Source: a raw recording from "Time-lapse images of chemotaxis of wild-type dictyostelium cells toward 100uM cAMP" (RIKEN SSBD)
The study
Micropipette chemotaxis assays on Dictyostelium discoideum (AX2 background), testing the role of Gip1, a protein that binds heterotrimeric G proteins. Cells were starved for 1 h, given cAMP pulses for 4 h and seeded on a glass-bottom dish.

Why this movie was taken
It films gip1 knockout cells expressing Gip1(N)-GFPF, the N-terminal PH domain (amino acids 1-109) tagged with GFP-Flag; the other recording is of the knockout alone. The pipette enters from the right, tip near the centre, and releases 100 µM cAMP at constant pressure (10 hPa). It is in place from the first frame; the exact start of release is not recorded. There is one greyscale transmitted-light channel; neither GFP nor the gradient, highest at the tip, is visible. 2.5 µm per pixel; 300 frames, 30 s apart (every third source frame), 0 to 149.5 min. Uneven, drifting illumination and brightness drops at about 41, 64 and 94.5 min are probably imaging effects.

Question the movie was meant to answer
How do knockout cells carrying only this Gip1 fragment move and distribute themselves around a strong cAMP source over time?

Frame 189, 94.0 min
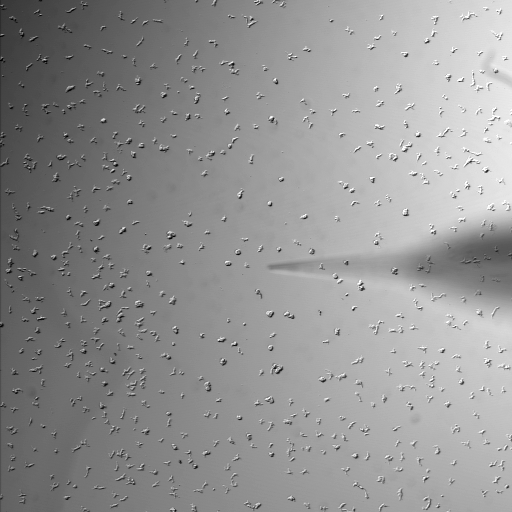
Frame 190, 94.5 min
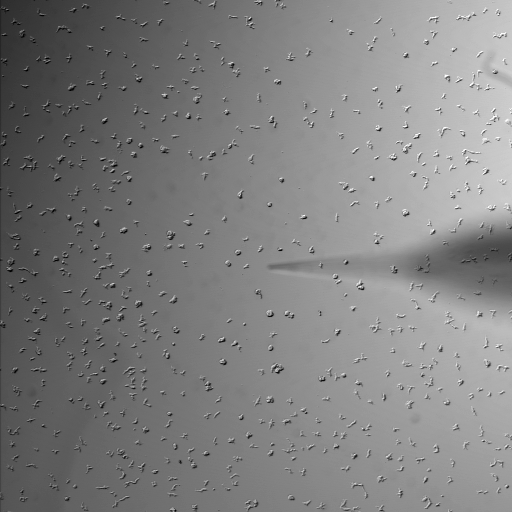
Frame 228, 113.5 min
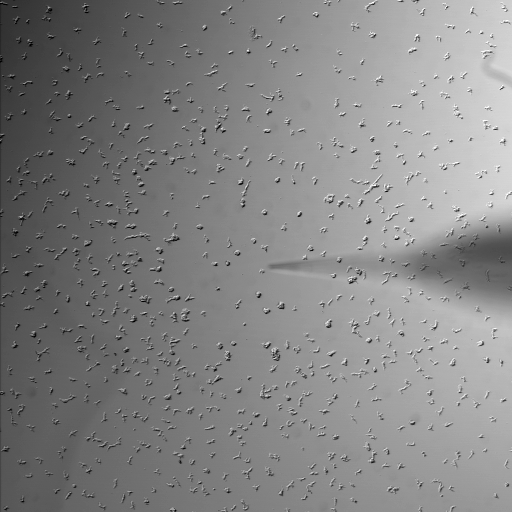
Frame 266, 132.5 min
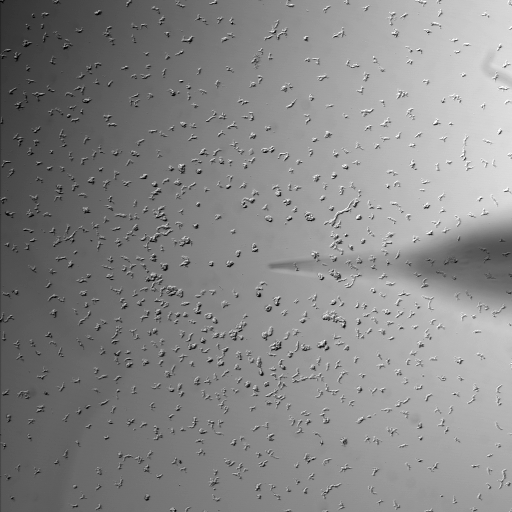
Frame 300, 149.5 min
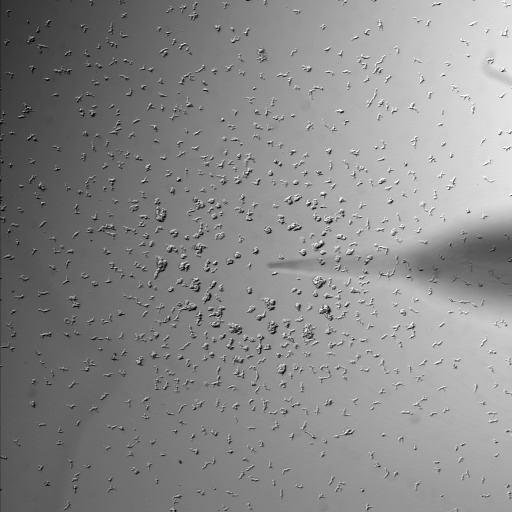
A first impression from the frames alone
The unguided zone shrinks with time, which a fixed saturation radius would not produce. The movie shows the belt crest at about 360 µm from the tip at 113.5 min, 290 µm at 132.5 min and 200 µm at 149.5 min. Its inner edge moves from about 190 to 140 µm and then to within 100 µm. Ground where cells were unguided at 64-94 min is therefore crossed later by guided cells, though slowly. A constant 100 µM source with receptors that saturate above a fixed cAMP level should give a boundary that stays put, or one that expands as cAMP builds up. A shrinking boundary suggests (inference) that something changes: the growing crowd may degrade cAMP with its own phosphodiesterase, pipette output may decline, or the cells' sensing range may shift upward. This weakens the reading that cells without functional Gip1 simply fail above a threshold. The movie also ends while the ring is still moving, so its final position is unknown.

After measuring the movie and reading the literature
Cell ring closes in; guidance limit may not
The ring of amoebae around the signal-filled needle does tighten with time in both movies, but cells from farther away crawling in at nearly unchanged speeds are enough to account for most of it, so the tightening by itself does not show that the unguided zone shrinks.

What could not be tested comes first: these files hold no gradient dye, no wild type and no manipulation of cAMP breakdown, so the cause of any boundary change is untested. There is one movie per strain.

Gip1-knockout Dictyostelium carrying only the N-terminal Gip1 fragment gather in a ring around a 100 µM cAMP pipette. The first reader saw the ring tighten and inferred that the zone where guidance fails is shrinking.

The tightening is real: the crest moves from 470 µm at 95 min to 190 at 149, and it survives recentring and a fixed threshold. It occurs in 2 of 2 movies.

The inference is weaker. In the knockout, the radius at which inward speed falls to half its far value stays at 302-344 µm from 70 to 166 min while the ring contracts. Ring radius and guidance boundary are therefore separable. In the main movie the half-speed radius of all cells does fall, 321 to 188 µm, but this pools sparse residents with incoming cells. At 90-105 min and 200-350 µm, 4/28 residents and 10/11 newcomers move inward faster than 3 µm/min. Newcomer speed shows no significant rise after 95 min in any of three radius bins, whereas all-cell speed rises in all three. A newcomer profile frozen at 105-120 min predicts the final crest at 184 µm (observed 190) and edge at 107 (observed 90). A fixed profile is thus sufficient in the main movie, not proven.

Against this reading: newcomer intervals allow a modest rise, and one label choice gives one. Residents in the main movie speed up by propagated labels, though not significantly in unbroken tracks. Far-field speed rises. In the knockout, newcomer speed falls slightly and the frozen profile contracts too far, as crowding might cause.

The reader is right that a pure distance threshold is too simple, but the resident/newcomer contrast is exposed to selection: newcomers had to move in to be counted. Before the crowd arrives, in-field cells beyond 450 µm begin moving inward at about 50-60 min in both movies; in the main movie those at 350-450 µm start at 70-90 min. Recovery, maturation, a late gradient or poor responders could explain this.

The nearest paper opened, PMC6219514, reports reduced chemotaxis of knockout cells near the tip, sorted by distance; the time course is what remains. Delayed breakdown of saturating attractant is modelled in PMC7066204. The probable source paper was not available.

Conclusion: true observation, probably ordinary cause; a modest boundary shift in the main movie is not excluded.

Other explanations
1. The crowd degrades cAMP and moves the boundary inward (0.15 as main cause in the main movie, <0.1 in the knockout). For: main-movie residents appear to speed up as the crowd arrives. Against: the denser knockout crowd (coverage at 200-300 µm 0.53 against 0.43 at 135 min) brings no inward shift. Not directly testable here.
2. Pipette output declines (0.1). Against, in the knockout: constant half-speed radius. Untested in the main movie.
3. Cells regain sensitivity or mature, or the gradient starts late or relaxes (0.4 as contributor to the EARLY phase). For: cells followed from the start begin moving inward at about 50-60 min at 550-700 µm and 450-550 µm, and in the main movie at 70-90 min at 350-450 µm; inside 250 µm they stay at or below 0.5 µm/min to 100 min (n=9-33 per bin). In the knockout the 350-450 µm bin (n=9) starts about as early as those outside it, so the inward order is less clear there. These alternatives cannot be separated.
4. Poor-responding residents, or selection: newcomers must move in to be counted and residents must stay (0.6 as a large part of the gap). Fits checks.
5. Imaging or averaging artefact (<0.03 for the contraction). Radial averaging about the tip blurs edges but recentring and a fixed threshold keep it. Pooling residents with newcomers does create much of the apparent boundary shift.

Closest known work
Nearest opened: PMC6219514: same assay, dose and knockout; loss of guidance near the tip by distance. Left as new relative to the passages read: the time course of the ring in two movies, and the split between residents and newcomers.
PMC8369479 (opened): review; gip1-null cells lose chemotaxis at higher cAMP, and full-length Gip1 including the PH domain is needed for developmental rescue. No ring kinetics.
PMC7066204 (opened): models and assays in which cells break down saturating attractant and start after a delay; closest source for the reader's degradation idea, different assay.
PMC4992739 (opened): model of single cells lowering local attractant; simulation only.
PMC8362602 (opened): c2gapA- cells with impaired chemotaxis in gradients above 1 µM; same kind of defect, different gene.

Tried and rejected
A first detector missed crowded cells and was replaced. Cell elongation gave no separate marker of responsiveness. Resident speed against the passing front gave only a weak trend, similar for isolated cells. Paired tests on unbroken resident tracks: main p=0.13-0.31; knockout p=0.035-0.41, one of three nominally significant. The newcomer half-speed radius in the main movie is mostly off-scale, so fixed-radius slopes were used. At 80-95 min only 2 unbroken newcomer tracks existed in the main movie, so that window was not tested. A fragment bootstrap gave a significant newcomer fall at 200-250 µm in the main movie; the sector bootstrap does not. One run returned nothing and was repeated.

